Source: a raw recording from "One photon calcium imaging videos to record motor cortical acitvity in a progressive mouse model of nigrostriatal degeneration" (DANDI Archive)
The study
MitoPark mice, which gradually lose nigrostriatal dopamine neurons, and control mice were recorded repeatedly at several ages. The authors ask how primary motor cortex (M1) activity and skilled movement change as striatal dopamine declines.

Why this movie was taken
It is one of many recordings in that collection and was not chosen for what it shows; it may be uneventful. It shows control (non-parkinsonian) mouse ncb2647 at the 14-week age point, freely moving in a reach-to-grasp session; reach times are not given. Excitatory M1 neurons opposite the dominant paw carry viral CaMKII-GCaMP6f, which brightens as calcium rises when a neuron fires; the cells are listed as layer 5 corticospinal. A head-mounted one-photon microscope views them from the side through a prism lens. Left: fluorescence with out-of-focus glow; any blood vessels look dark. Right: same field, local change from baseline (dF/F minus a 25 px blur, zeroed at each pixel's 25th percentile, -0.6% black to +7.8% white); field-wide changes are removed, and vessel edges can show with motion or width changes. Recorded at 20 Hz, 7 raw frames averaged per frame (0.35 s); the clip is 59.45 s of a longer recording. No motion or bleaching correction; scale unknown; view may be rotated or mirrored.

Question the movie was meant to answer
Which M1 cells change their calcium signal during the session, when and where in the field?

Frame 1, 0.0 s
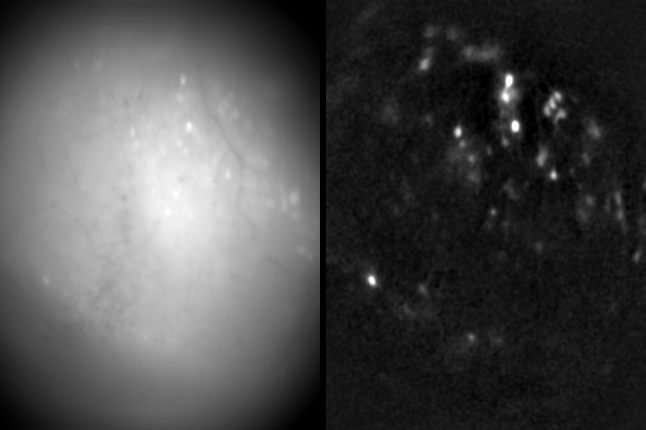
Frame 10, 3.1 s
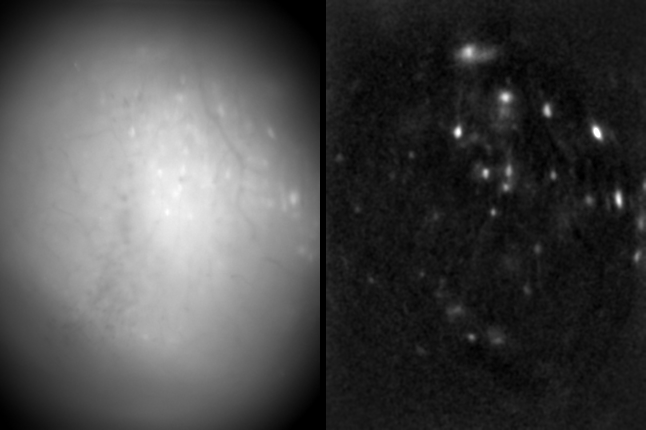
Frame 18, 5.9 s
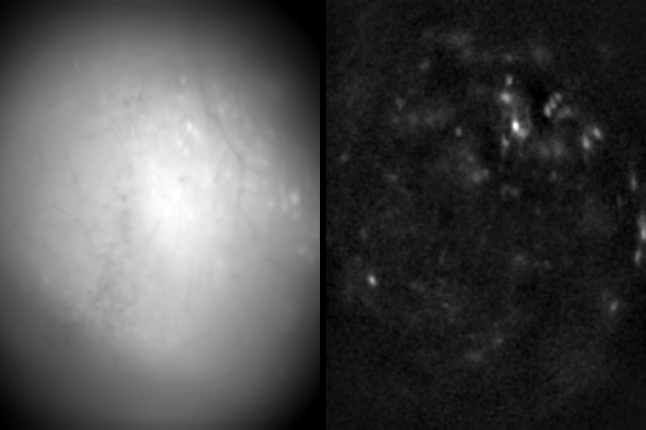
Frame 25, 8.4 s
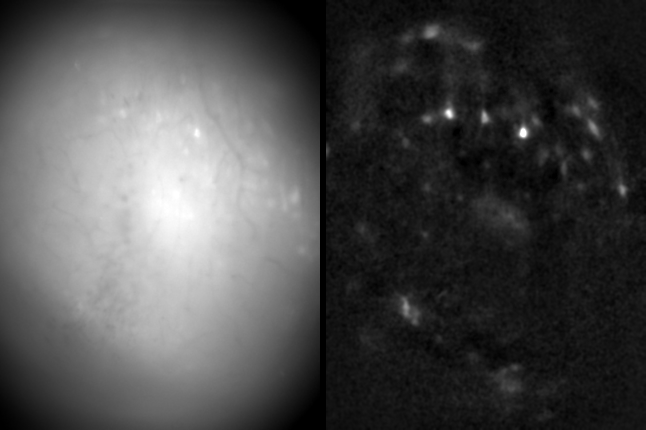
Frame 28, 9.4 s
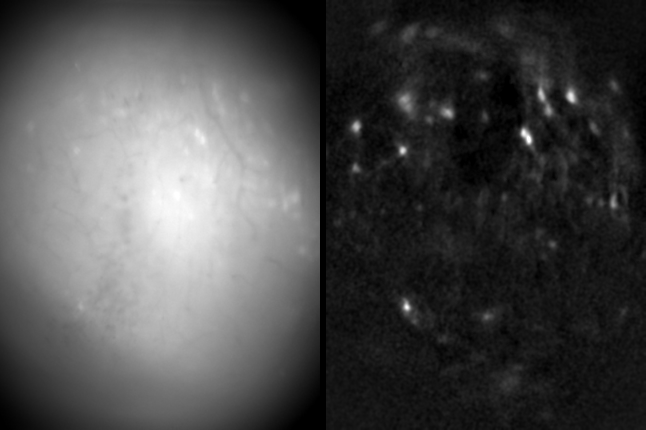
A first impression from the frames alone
The ensemble order seems to cycle about every 24-25 s through the whole minute, not just in one late rerun. The summary reports one rerun (29-34 s and 55-59.5 s). The contact sheets suggest it belongs to a longer cycle. Active spots at the same positions match by eye in these sets: column with far near-side cell at 0.0, 25.2 and 49.7 s; upper near-side neuron with its neighbour and the far near-side cell at 8.4, 32.2 and 57.4-57.7 s; upper-vessel group at 9.4, 33.9 and 59.5 s; dispersed near-side and central set at 10.5 and 35.0 s, almost spot for spot; two near-side margin cells with central cells at 13.3-13.6 and 38.8 s; upper-vessel pair with near-side partner at about 15.0 and 39.5 s; column with the process-bearing neuron at 20.3 and 44.1 s. The order is kept across most of the set, so the block from 8.4 to 15 s seems to be retraced at 32-39.5 s, and its opening part again from 57 s. Inference: the mouse may repeat a long behavioural cycle, such as approach, reach, retreat and return, so that each ensemble marks a phase of it. A posture-dependent focus shift could also repeat. The matches were picked by eye and some phases fail to match, so the cycle is imperfect.

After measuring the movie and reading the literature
Recurring motor cortex motifs, not a 25-second cycle
In one minute from one healthy mouse, overlapping groups of motor cortex cells lit up again in a similar order at least seven times in short bursts, and one longer episode occurred twice, but there was no steady 25-second cycle through the whole minute.

What failed or could not be tested comes first. The claim that the order cycles every 24-25 s through the whole minute does not hold. Only two of four stretches carry that lag, and three of three mid-clip comparisons show no shared order. Alignment to video, reach and pellet times, which would show the cause, cannot be run.

What is seen is recurrence, in one movie of one mouse. Among 127 spots there is a lag peak at 25.2-25.6 s beyond independently shifted cells. It comes from two kinds of episode. Removing pairs within both takes it to zero, while the same masks placed elsewhere never do (0 of 154). The masks were chosen after looking.

The first is a short motif at seven tested times, perhaps eight. Fifteen of 21 pairs exceed the random-pair level, nine of 21 after motion regression. Onset order agrees in 15 of 15 pairs, and in 13 of 13 testable after regression; the average beats shifted event times (p=0.006 and 0.032). Individually, only three of 15 pairs beat random windows. Its spacing runs from 4.8 to 19.7 s, so it is not a clock.

The second is a longer episode seen twice, at 28.5-33 and 54-58.5 s, among the best 0.05% of window matches with and without motion regression. I earlier counted an early third version as time-compressed. With the motif removed its order is lost (rho -0.46 and 0.23), so I withdraw that.

Tissue motion accompanies all eight motif times. Yet 15 of 20 motif cells respond in most held-out motifs and 0 of 20 in most motif-free shifts (12 and 3 after regression). Motion is therefore unlikely to be the main source, though it contributes: it lowers the 25.2 s value from 0.072 to 0.034.

Could processing create this? Averaging seven frames blurs order below 0.35 s but cannot place matching cells 25 s apart. Fixed-percentile zeroing and blur subtraction have no such period, and no consecutive frames are duplicates. The side-on one-photon projection can merge overlapping cells. The one-minute excerpt matters most: it holds just over two spacings, and a 25 s value is not unusual over all lags after block shuffling (p=0.196).

The likeliest cause is repeated task behaviour. In the authors' protocol the mouse must leave the slit or visit the back before another pellet. Whether the motif is a reach is inferred. None of five other mice shows a comparable band. The source paper already describes cell groups timed around the grasp; what is left is a modest, unaligned multi-second recurrence.

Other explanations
1. Motion/focus artefact as the main cause (about 10%). For: 8 of 8 motifs coincide with image shift; vessel-edge streaks; fewer motif pairs pass after motion regression (9 vs 15 of 21). Against: 15 of 20 motif cells respond (>1 z) in at least 3 of 5 held-out motifs but 0 of 20 in at least 2 of 3 motif-free shifts; after motion regression 12 of 20 vs 3 of 20. Axial focus was not measured separately, and regression also removes real movement-locked signal.

2. Intrinsic slow cortical sequence near 25 s (about 4%). For: peaks at 25 and 49 s. Against: no band in 2 of 4 blocks, irregular motif spacing, only about 2.4 periods.

3. Accidental spacing of a few states. Recurrence by chance about 3%. The particular 25 s value as accidental spacing of behavioural episodes is quite possible (block shuffle p=0.196) and is compatible with the favoured explanation.

4. Grooming, eating or turning instead of reaching: about 35% as the identity of the motif within the favoured explanation; not separable here.

5. Processing: see full report; about 2%.

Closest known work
- Nearest: PMC13252005 (opened in part), the source. Same: movement-locked M1 groups with different timing. Left here: unsupervised recurrence in one minute of one control mouse, and one longer episode seen twice, not tied to behaviour.
- PMC13149988 (opened, searched): M1 pyramidal cells in freely moving mice activate sequentially around lever presses. Same kind of order; different action, trial-aligned.
- PMC11246052 (opened, searched): reach-to-grasp box and pellet rule; no imaging. That it is the paper's methods reference 31 is inferred.
- PMC10175564 (opened, searched): temporally patterned corticospinal activity in precise pulls, head-fixed.
- PMC10781645 (opened, searched): minute-scale periodic sequences in entorhinal cortex, not in parasubiculum or visual cortex; here no such regular cycle.
- PMC10601372 (abstract only): layer 5 IT cells stably encode skilled movement.

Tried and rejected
- Whole-minute cycle: rejected.
- Three matching run-ups with time compression: withdrawn. The third (5.6-8.6 s) loses its order without the motif, and warp scores are inconsistent (best 1.5x at r=0.25 for one target, flat 0.22-0.23 from 0.6x to 2x for the other). The earlier slope of 1.9 came from free best matches, and onset slopes were 0.64.
- Permutation p-values for single order pairs were too generous; replaced by random-window and event-train-shift nulls.
- The first 28-pair count (15 of 28; 9 of 28 after motion regression, minimum r -0.12) included 59.2 s, where the template runs past the clip end; redone with 7 events.
- First FFT registration underestimated a known x shift; replaced for displacement. Traces kept the first; unregistered traces give the same peak, 25.55 s.
- 9-15 s retraced by 34-40 s as one block: weak (rho 0.29, p=0.04).

